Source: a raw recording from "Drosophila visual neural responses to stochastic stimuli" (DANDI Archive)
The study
The authors image neurons of the motion-detection circuit in the optic lobe of living fruit flies by two-photon microscopy while the flies view visual stimuli. They alter ion channel expression in single cell types to ask how the timing of excitatory and inhibitory inputs relates to the speed tuning of motion detection.

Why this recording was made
It is one of many, from control and manipulated flies, collected to measure the responses of individual cell types. This female fly has a dominant-negative Shaker potassium channel in Mi1, a medulla neuron that excites the direction-selective T4 cells. Mi1 carries GCaMP6f, which brightens as calcium rises (excitation 930 nm). There is one fluorescence panel. The clip is an excerpt, raw frames 4741-5520 of 10105, with 4 averaged per frame: 195 frames, about 0.31 s apart, 0 to 59.69 s, assuming the stated 13 Hz (the series header says 3 Hz, taken to be an error). Averaging blurs faster changes. Contrast is fixed, with 1 px smoothing and 2x enlargement. Frames appear already motion-corrected, which can leave black margins and jumps; bleaching is not corrected. Scale, orientation and what was shown during the clip are not recorded. Horizontal stripes or uniform flicker are probably stray stimulus light. No structure is labelled. The clip was not chosen for its content and may be uneventful.

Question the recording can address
Does GCaMP6f fluorescence in these Mi1 neurons change over the minute, and if so where and when?

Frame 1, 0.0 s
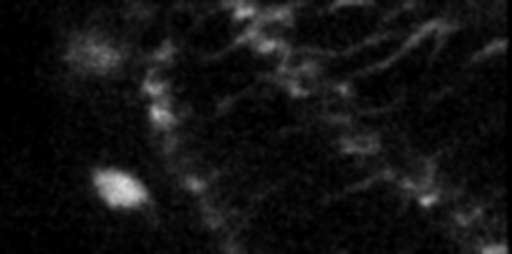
These are Mi1 neurons in the medulla, one per visual column. In earlier work, light increments hyperpolarise L1, which relieves glutamatergic inhibition in the ON pathway, and GABAergic inhibition also shapes the Mi1 response (PMC6845231). Mi1 then depolarises, calcium enters its terminals, and acetylcholine released in the proximal medulla excites T4. Here a dominant-negative subunit should weaken the Shaker A-type potassium current, which normally helps limit and speed repolarisation, so Mi1's depolarisations might be larger or longer. GCaMP6f reports the calcium that follows, although the 0.31 s averaging will hide fast kinetics, and this clip alone has no control fly for comparison.

At the start, the GCaMP6f signal is concentrated in two rows of varicosities, linked in places by thin, dimmer neurites. This fits layered Mi1 arbors joined by columnar axons, which classically branch in M1, M5 and M9-10. The bright, smooth oval is probably a cell body, and the diffuse patch near the upper end of the first row may be another lying out of focus. If so, the row beside them is probably the distal arbor, but no layer is labelled. Differences in brightness reflect expression, cell volume and focus as well as calcium, so a single frame cannot show which arbors are active; this frame serves as the reference.

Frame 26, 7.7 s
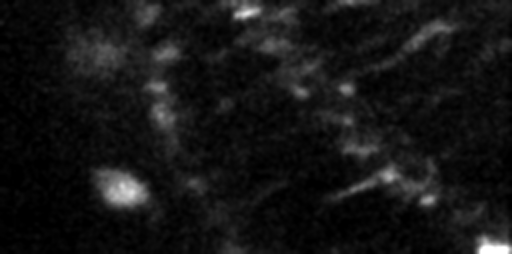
The Mi1 arbors probably lost calcium together, stayed low for about 4.5 s and then began to regain it, as ON cells would when excitatory drive stops and returns. GCaMP6f stayed fairly bright in both rows for about 2.5 s, had fallen to about half by 3.1 s, remained nearly flat to 7.4 s and had risen in both rows by 7.7 s. The in-focus cell body dimmed only about 20%, and a thin neurite crossing between the rows stayed traceable at similar brightness, so neither failing illumination nor a loss of focus explains the fall. Shared darkening then brightening could drive such a cycle, but the stimulus is unknown.

Some columns kept their own time. Varicosities of the lower second row flared at 0.3-0.6 s and then settled, before the shared fall. Later, the slanting neurite entering that row and the terminal at its far end jumped to nearly three times their resting level by 7.1 s, about 0.6 s before most arbors rose. A sudden gain along neurite and terminal together fits one cell depolarising through column-specific input. The lower distal varicosities, by contrast, still lagged at 7.7 s. Without a control, the slow cycle says nothing about Shaker.

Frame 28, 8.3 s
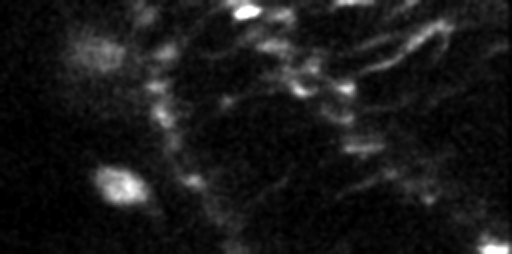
Most Mi1 arbors probably gained calcium over these 0.6 s while one neuron, or a small local group, lost it. GCaMP6f brightened through 8.0 and 8.3 s in many varicosities of the second row, and the lower distal varicosities that had lagged also recovered. Over the same interval the neurite singled out earlier dimmed along with its terminal, to less than half by 8.3 s. A drop this quick is within GCaMP6f's range, and its spread along neurite and terminal fits one cell repolarising. Neighbouring columns could differ this way if a patterned stimulus reached them at different times, but the stimulus is unknown.

A focus shift is a weaker explanation, because the thin neurite crossing between the rows held its brightness. The neurites beyond the second row brightened in step with the varicosities they join, as the axons of the same active cells would, and the diffuse patch and cell body rose modestly too. The opposite changes rule out a uniform change in illumination as the whole explanation.

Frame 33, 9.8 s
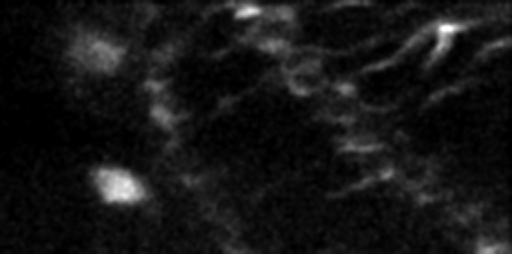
Mi1 arbors in both rows probably held their calcium for about 1.2 s, then lost much of it together. GCaMP6f flickered little in most varicosities from 8.3 to 9.5 s, then fell within one frame, by 9.8 s, by roughly a third to a half in the main and lower distal varicosities and the upper second row. The cell body dimmed about 15%, so illumination did not simply fail, and the thin slanting neurite and a neurite beyond the second row lost nothing, so the plane was not simply lost either. A brief fall in shared excitatory drive fits best.

Beyond the second row, what looks like one bent process is probably two axons running together. The bend and its side branch brightened steadily from 8.9 s and stayed bright at 9.8 s, while the long limb faded with the varicosity it reaches. One neuron could thus have gained calcium as its neighbour lost it, as expected of Mi1 cells serving different columns. If these processes are Mi1 axons continuing inward, the second row may be the M5 arbor, with M9-10 deeper.

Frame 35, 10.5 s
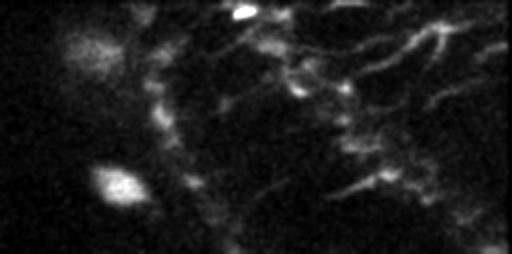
Mi1 arbors in both rows probably regained calcium, so the low seen at 9.8 s was a brief interruption of a longer raised period. GCaMP6f rose in the lower distal varicosity and along the slanting neurite by 10.2 s, then more strongly by 10.5 s in the main distal varicosities, the second row and the bright varicosity at its upper end. The slanting neurite and its terminal, which earlier dimmed while their neighbours brightened, now rose with them, as would happen if shared excitatory drive reached those columns.

A small brain movement did occur, because the neurites were smeared at 10.2 s and crisp at 10.5 s. Sharper focus raises peak brightness, but here the summed signal of the varicosities increased as well, and the cell body and diffuse patch rose too, so calcium entry probably dominates. The bend beyond the second row dimmed as its long limb brightened, again as two neighbouring axons would. This low lasted well under 1 s, against about 4.5 s for the first, so the two are probably different kinds of event.

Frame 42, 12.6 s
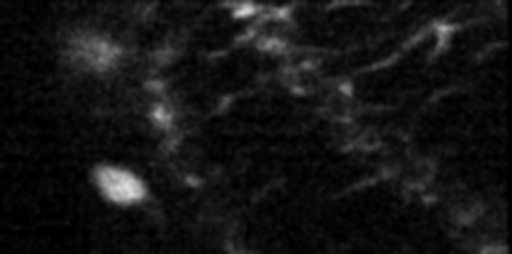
Mi1 arbors probably lost calcium in one column first, then more widely. GCaMP6f faded in the slanting neurite and its terminal from about 11.1 s until both were faint at 12.3 s. Meanwhile the main distal varicosities and upper second row dipped at 11.7 s, then recovered to their highest level of this raised period by 12.3 s. This second mismatch makes different drive to neighbouring columns more plausible, since the thin neurite between the rows stayed steady and gives no sign of a tilt.

By 12.6 s, both rows had dimmed within one frame, by about 40%, while the in-focus cell body dimmed only slightly, which again fits shared repolarisation more than lost illumination. The bend's side branch stayed visible as its long limb faded, consistent with two axons. If this fall continues, it would come about 10 s after the first sustained fall near 3 s, with the brief dip at 9.8 s superimposed, so a slow repeating stimulus is possible although two falls cannot establish it.

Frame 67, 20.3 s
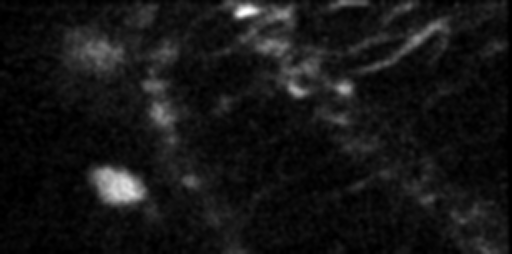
Mi1 arbors in both rows probably stayed low in calcium for nearly 5 s, then regained it together. The drop that began by 12.6 s deepened by 12.9 s: GCaMP6f then stayed flat and faint in the distal varicosities and upper second row through 17.5 s, rose by 17.8 s, stayed high near 18.5-19.4 s and eased by 20.3 s. The arrangement of varicosities persisted while dim, and the in-focus cell body dimmed only modestly. Both this fall and this return follow the first ones by about 10 s, so a repeated loss and return of excitatory drive is more plausible than chance or drift.

Not every column followed this course. The varicosity at the second row's lower end was very bright at 17.5-17.8 s and again at 18.5-19.1 s, then faded. The bend's side branch brightened by 16.3 s, during the shared low, and faded by 18.5 s as the long limb came up. Thin neurites between the rows kept their contrast throughout, so these look like neurons driven at different times rather than tissue tilting.

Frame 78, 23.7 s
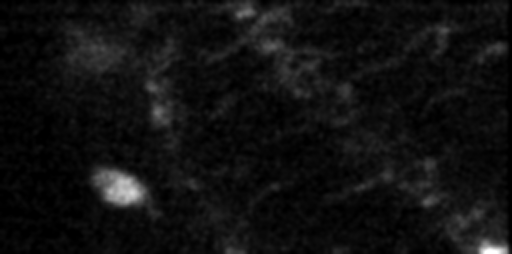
Mi1 arbors in the distal row and upper second row probably kept raised calcium for about 2 s, then lost it together, making the third such fall about 10 s apart. GCaMP6f dipped near 20.6 s, recovered by 21.2 s, weakened from 21.8 s and partly revived at 22.5 s in the upper second row, although the lower distal varicosity had already faded. It then fell by 22.8-23.1 s and remained low at 23.7 s. The cell body dimmed only slightly. That speed is within GCaMP6f's range, so shared repolarisation is the simplest reading.

Structures did not exchange. The bend's long limb faded with its varicosity, while its side branch, the slanting neurite and the lower second row stayed at the modest level they already had and only looked clearer against dimmer arbors. The varicosity at the second row's lower end did the opposite of the rest, lighting up by 23.1 s and becoming very bright at 23.4-23.7 s, which suggests local calcium entry in a column driven separately.

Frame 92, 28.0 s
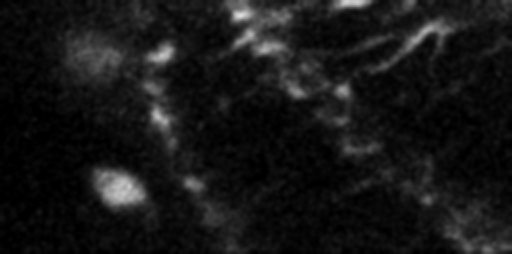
The return of bright arbors by 28.0 s probably reflects Mi1 neurons gaining calcium together, again about 10 s after the previous return. Both rows stayed low from 23.7 to 27.4 s, then GCaMP6f rose steeply by 27.7-28.0 s in the distal row and upper second row, while thin neurites elsewhere kept their contrast. The brain did jolt at 25.2 s, when the arbors blurred, but the picture recovered in the next frame and no lasting change of plane followed.

Several columns were active during the shared low. The lower second row and the varicosity near the slanting neurite brightened at 26.2 s and again at 27.1 s, the lower-end varicosity peaked at 27.1-27.4 s, and the bend and side branch rose from 25.5 s. As the main rise came, those local signals subsided, the long limb brightened and a compact varicosity flashed at the distal row's upper end. Different neurons were therefore probably excited in succession, as a patterned stimulus could do, although its content is unknown.

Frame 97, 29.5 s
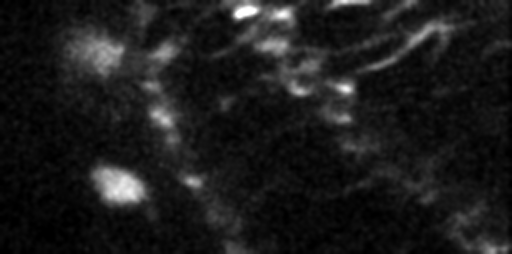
Mi1 arbors in the distal row and upper second row probably underwent brief, shared changes in calcium within a raised period. GCaMP6f weakened there through 28.3 and 28.6 s, recovered in one frame by 28.9 s, eased at 29.2 s and was high again at 29.5 s, strongest relative to its own average in the varicosity where the bend's long limb meets the second row. GCaMP6f could follow such changes, the long limb rose and fell with that varicosity, and both limbs of the bend remained in view.

The slanting neurite stayed at its resting level through every swing, which argues against the tissue rocking in depth and suggests that its column was not driven now. The diffuse patch followed the arbors, becoming much brighter by 29.5 s, so it may be a responding cell body or out-of-focus arbor rather than a guide to focus. Rapid fluctuations on top of a slow rise would be expected if the visual input also varied within this period, but the stimulus is unknown.

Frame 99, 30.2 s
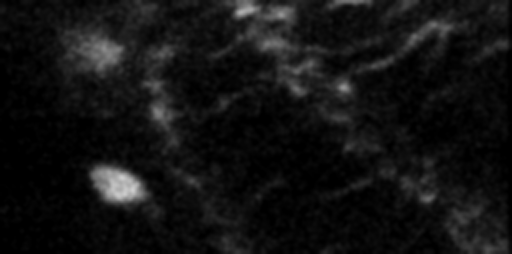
Mi1 arbors in the distal row and upper second row probably lost calcium within about 0.3 s. GCaMP6f held in the upper second row through 29.8 s, with its ring of varicosities brighter still, then fell by 30.2 s across both rows, by about 40% in the main distal varicosities and more than half in the lower ones. The cell body fell only about 15%, and the bend dimmed but kept both limbs. A shared fall in excitatory drive is therefore reasonable, and its one-frame speed resembles the drop at 9.8 s, which was quickly reversed.

The slanting neurite and its terminal did not take part. They stayed at the same low level before and after the fall, and look clearer only because their surroundings dimmed. The fragment between the rows brightened at 29.8 s and faded at 30.2 s with the varicosities, so it probably belongs to one of the active neurons. Neither observation requires movement of the tissue.

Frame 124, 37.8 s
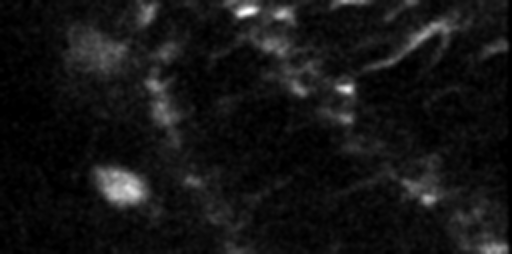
Mi1 arbors in both rows probably stayed partly raised to 31.7 s, lost calcium for about 5 s and then gained it again, repeating the slow cycle for a fourth time. By 31.7 s GCaMP6f had recovered in the distal varicosities and uppermost second row, but both fell from 32.0 s and were flat and faint from 32.6 to 37.5 s. The whole set then brightened by 37.8 s, 10 s after the previous rise. The cell body and diffuse patch dimmed and recovered with them, to different degrees, and the slanting neurite held its resting level, so focus need not explain the low.

Some neurons led. The lower-end varicosity flashed at 36.0-36.3 s and again at 37.5 s, the varicosity near the slanting neurite brightened from 36.6 to 37.5 s, and the long limb with the varicosity it reaches climbed from about 36.6 s, a full second before the upper second row. The limb and its varicosity rising together, early, fit one axon depolarising ahead of its neighbours. Differently timed columnar input could produce this order, although the stimulus is unknown.

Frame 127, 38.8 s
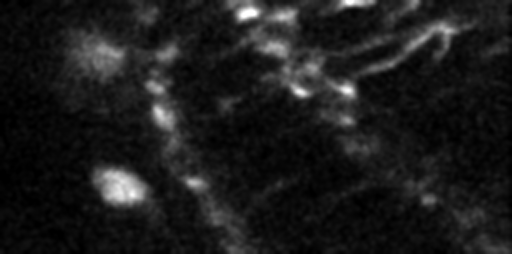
Mi1 arbors in the distal row and upper second row probably kept gaining calcium over this second. GCaMP6f rose in the upper distal varicosities by 38.2 s, softened as the tissue blurred at 38.5 s, then became bright and crisp along most of the distal row and upper second row by 38.8 s. Sharper focus contributes to that last step, but the summed signal of the varicosities grew as well: about 30% in the main distal group and 50% in the second row's ring.

Meanwhile, the varicosities of the lower second row and its lower end faded, mostly by 38.2 s, so the columns that led the rise were also the first to fall. A compact varicosity at the uppermost end of the distal row had flashed at 37.8 s and also declined, as a brief response to onset would. A second neurite beside the bend's long limb brightened in step with the ring of varicosities it joins, and is probably the axon of those cells becoming active rather than new tissue entering the plane. The diffuse patch brightened too.

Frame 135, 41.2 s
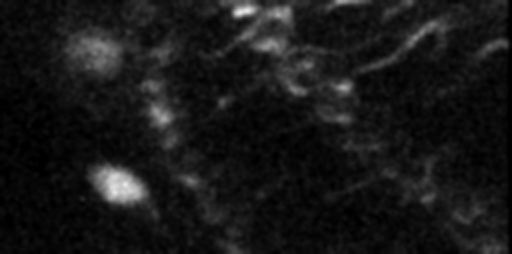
Mi1 arbors in both rows probably lost calcium briefly, regained it, then lost it again, and the first dip is among the clearest rapid calcium changes here. GCaMP6f peaked in the upper second row at 39.7 s, fell in both rows by 40.0 s, by about 40% in the main distal varicosities and more in the lower ones, and largely recovered by 40.3 s. The same ring of varicosities and both limbs of the bend remained recognisable throughout. The cell body dimmed about 20% and recovered too, while the varicosity at the second row's lower end was brightest at 40.0 s, fading afterwards, so lost illumination cannot explain the dip. Briefly reduced excitatory drive could, although a small, quickly reversed movement remains possible.

The second drop, by 41.2 s, resembles it in being shared: both rows, the cell body and the diffuse patch all fell by about a fifth to a half. The slanting neurite and the fine processes of the lower second row barely changed, which again fits neurons losing drive better than the tissue leaving the plane.

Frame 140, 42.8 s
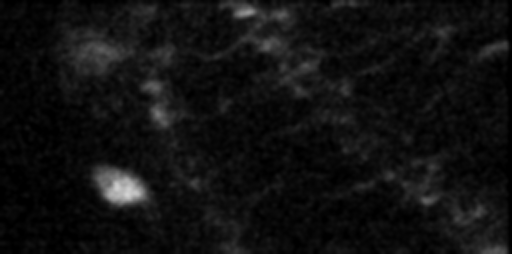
Mi1 arbors in the distal row and upper second row probably continued to lose calcium, reaching the next of their regular lows. GCaMP6f fell in steps over about 1.6 s rather than in one frame: most varicosities held near their 41.2 s level to 41.5 s, weakened by 41.8 s and fell clearly by 42.2 s, when the bend's long limb dropped with them, reaching a low plateau near 42.8 s. Such a decline is slower than GCaMP6f's own decay requires, so it could reflect excitatory drive waning gradually or calcium being cleared slowly. Without a control fly, it cannot be attributed to weakened Shaker current.

The plane seems to have held. The lower second row, the varicosity near the slanting neurite, and the slanting neurite itself stayed at their resting levels, and thin neurites between the rows are easier to trace mainly because the varicosities around them are dimmer. The diffuse patch faded with the arbors, as it has before. The cell body also dimmed, by about a fifth, so the fall probably reached it weakly.

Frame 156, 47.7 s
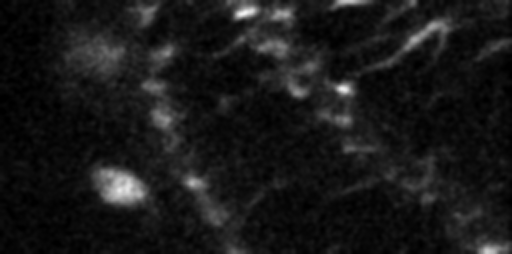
Mi1 arbors in the distal row and upper-to-middle second row probably stayed low in calcium for about 5 s, then gained it within about 0.6 s. GCaMP6f was flat and faint there through 47.1 s. By 47.7 s it had risen strongly in the lower distal varicosities, the upper second row and a compact varicosity where the bend's long limb meets that row, 10 s after the previous rise.

The order helps: the long limb was already traceable, though dim, at 46.2 and 46.8 s, so this neurite was in the plane before it brightened. It rose by 47.1 s and its varicosity by 47.4 s, just before the rest. The cell body gained about a quarter and the diffuse patch about half, far less than the most responsive varicosities. Renewed excitatory drive, reaching one column slightly early, explains all of this.

The varicosity at the row's lower end had flared by 46.2 s, before the others, and eased at 46.8 s. Elsewhere in the lower second row little changed at first, with only a slight gain by 47.7 s. Separate columnar inputs could explain this.

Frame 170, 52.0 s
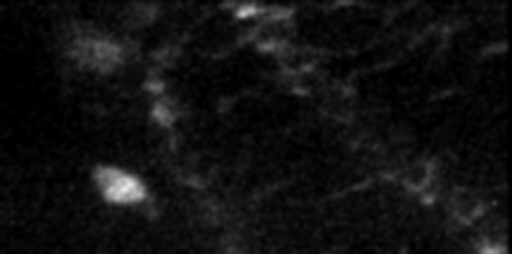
Mi1 arbors in both rows probably lost calcium partly, regained it by 49.8 s and lost it again by 52.0 s. At 48.3 s two upper distal varicosities brightened while the lower distal one nearly faded, so different columnar drive probably split the row. The shallow low at 49.2 s is harder to interpret, because the brain jolted and arbors and cell body blurred together.

Shared excitation probably underlies the rise in the distal row and upper second row by 49.8 s, when the second neurite beside the bend brightened with the ring it joins. The varicosity near the slanting neurite then flared at 50.5 s and again, with its neighbours in the lower second row, at 51.1 s, while the main arbors were already declining: a local calcium rise in another column. The decline to 52.0 s took about 1.5 s and left the slanting neurite at its usual level.

The cell body's outline rounded as activity rose because its edge nearest the diffuse patch brightened more than its core. That could be a second, more responsive body overlapping the first, so shape alone does not show a change of plane.

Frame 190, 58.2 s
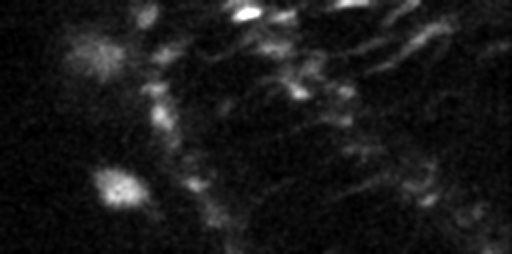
Mi1 neurons probably stayed low in calcium for about 5 s, then gained it together within about 0.6 s. GCaMP6f rebounded briefly at 52.3 s, then remained dim in both rows from 52.9 to 57.5 s. It began rising at 57.8 s and by 58.2 s had risen strongly in the distal varicosities, including the lower ones, and in the upper and middle second row. The main distal varicosities kept their arrangement as they brightened, so shared excitatory drive is likely.

The timing strengthens this. Sustained rises have now begun near 7.7, 17.8, 27.7, 37.8, 47.7 and 58 s, about 10 s apart each time, with roughly 5 s high and 5 s low and faster dips superimposed. Such clock-like spacing suits a repeating stimulus better than irregular body movement, and in earlier work Mi1 calcium rises in response to 5 s full-field flashes (PMC6845231), but the stimulus here is unknown.

Other columns departed from the cycle. The lower-end varicosity flashed at 53.2-53.5 s, during the low, and the varicosity near the slanting neurite flashed at 57.8 s, one frame before the main rise.

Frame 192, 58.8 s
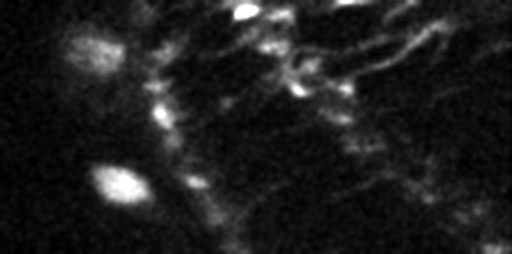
The rise in Mi1 arbors continued, probably because calcium kept entering under shared excitation. GCaMP6f increased in the main and lower distal varicosities and upper second row, reaching by 58.8 s among the highest levels of the minute. The long limb and the second neurite beside it brightened along with the varicosities they join, as axons of those same cells would, and the ring of varicosities sharpened.

The cell body brightened by nearly half and the diffuse patch by half, so the response was not confined to the arbors. The cell body became a smoother oval because its edge, which responds more than its core, filled in. Meanwhile the slanting neurite and its terminal stayed at their resting level, and the thin neurites between and beyond the rows did not fade, which leaves little need for a change of depth.

The compact varicosity at the distal row's uppermost end had flashed at 58.2 s and declined while others climbed. It did the same after the 37.8 s rise, so it may be a phasic response to onset, in contrast with the sustained gain around it.

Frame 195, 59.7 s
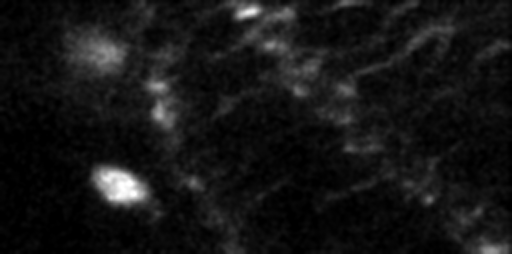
Mi1 arbors in both rows probably lost some calcium as the clip ended. GCaMP6f eased in the main distal varicosities from 59.1 s, then fell in one frame by 59.7 s across most of both rows, by about a third to a half. The bend dimmed in that frame but kept both limbs, and the cell body lost only about a tenth, so reduced excitatory drive could account for the drop. It comes less than 2 s into a raised period, like the brief dips seen at 9.8 and 30.2 s, and so is not yet the next sustained low. The varicosity at the second row's lower end flared at 59.1 and 59.4 s, before the main fall, and faded with it. The slanting neurite was slightly brighter at 59.1 s but otherwise at rest, so nothing indicates a lasting shift of plane.

Over the minute, then, Mi1 fluorescence clearly changed, mostly in the arbors and repeatedly together, on a cycle of about 10 s that calcium explains better than movement. Small, brief movements remain mixed in. Without the stimulus or a matched control fly, Shaker's contribution remains untested.

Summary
Mi1 neurons carry light-increment signals through the medulla to T4. In earlier work, light hyperpolarises L1 and relieves glutamatergic inhibition, with GABAergic inhibition also contributing (PMC6845231); calcium then enters Mi1 terminals, and acetylcholine release excites T4. Dominant-negative Shaker should weaken a repolarising current here.

GCaMP6f rose and fell on a regular cycle in two rows of varicosities, probably distal and deeper layers of the columnar arbors. Rises began near 7.7, 17.8, 27.7, 37.8, 47.7 and 58 s, about 10 s apart, and each was followed by a low of nearly 5 s. In the responsive varicosities the high phase was about two to three times the low phase, and in the cell body about 1.4 times. Shorter dips were superimposed, including those at 9.8, 30.2 and 40.0 s, and both rows were falling again at 59.7 s.

Shared excitatory drive is the best explanation. Thin neurites that did not join the cycle kept the same contrast in high and low phases, so the plane did not change systematically. The brain did jolt briefly, for example at 25.2, 38.5 and 49.2 s.

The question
Yes: fluorescence changed strongly in most Mi1 arbors, together, on a cycle of about 10 s that accounts for roughly 70% of the variance of the most variable regions. Calcium is the likely cause, because axons rose with the varicosities they join while neighbouring neurites and the lower second row did not. A similar cycle of about 10 s appears in recordings from two other flies of this study, one of them an unmanipulated control, which points to the shared stimulus rather than this fly's movements or the Shaker manipulation. A few columns followed other timings. Small depth shifts cannot be excluded in single frames. Without stimulus timing or a matched control plane, the clip cannot reveal response kinetics or Shaker's effect.

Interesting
1. The arbors alternated between about 5 s high and 5 s low, with fast dips only clear in the high phase. This could mean that a varying stimulus alternated with a blank or dark interval. I am confident of the timing, fairly confident that a stimulus drives it, and unsure of its content. Aligning the recording with the stimulus log would test this.

2. Some neurons kept their own time. The slanting neurite and its terminal were strongly active only near 7-8 s and 10-12 s, the varicosities near them flared at 0.3-0.6, 26-27, 37, 50.5-51.1 and 57.8 s, and the bend beyond the second row is probably two axons, since its limb and side branch varied almost independently. Columns probably receive differently timed input; confidence is moderate. Receptive-field mapping of each terminal, with volumetric imaging, would test it.

3. The cell body varied less than the arbors, and unevenly: its edge nearest the diffuse patch rose about 1.7 times, its core about 1.2 times. Calcium may be largest in the arbor, with a second, more responsive body overlapping the first, but confidence is low. Ratiometric imaging of soma and arbors during known flashes, in control and Shaker-manipulated flies, would test this.

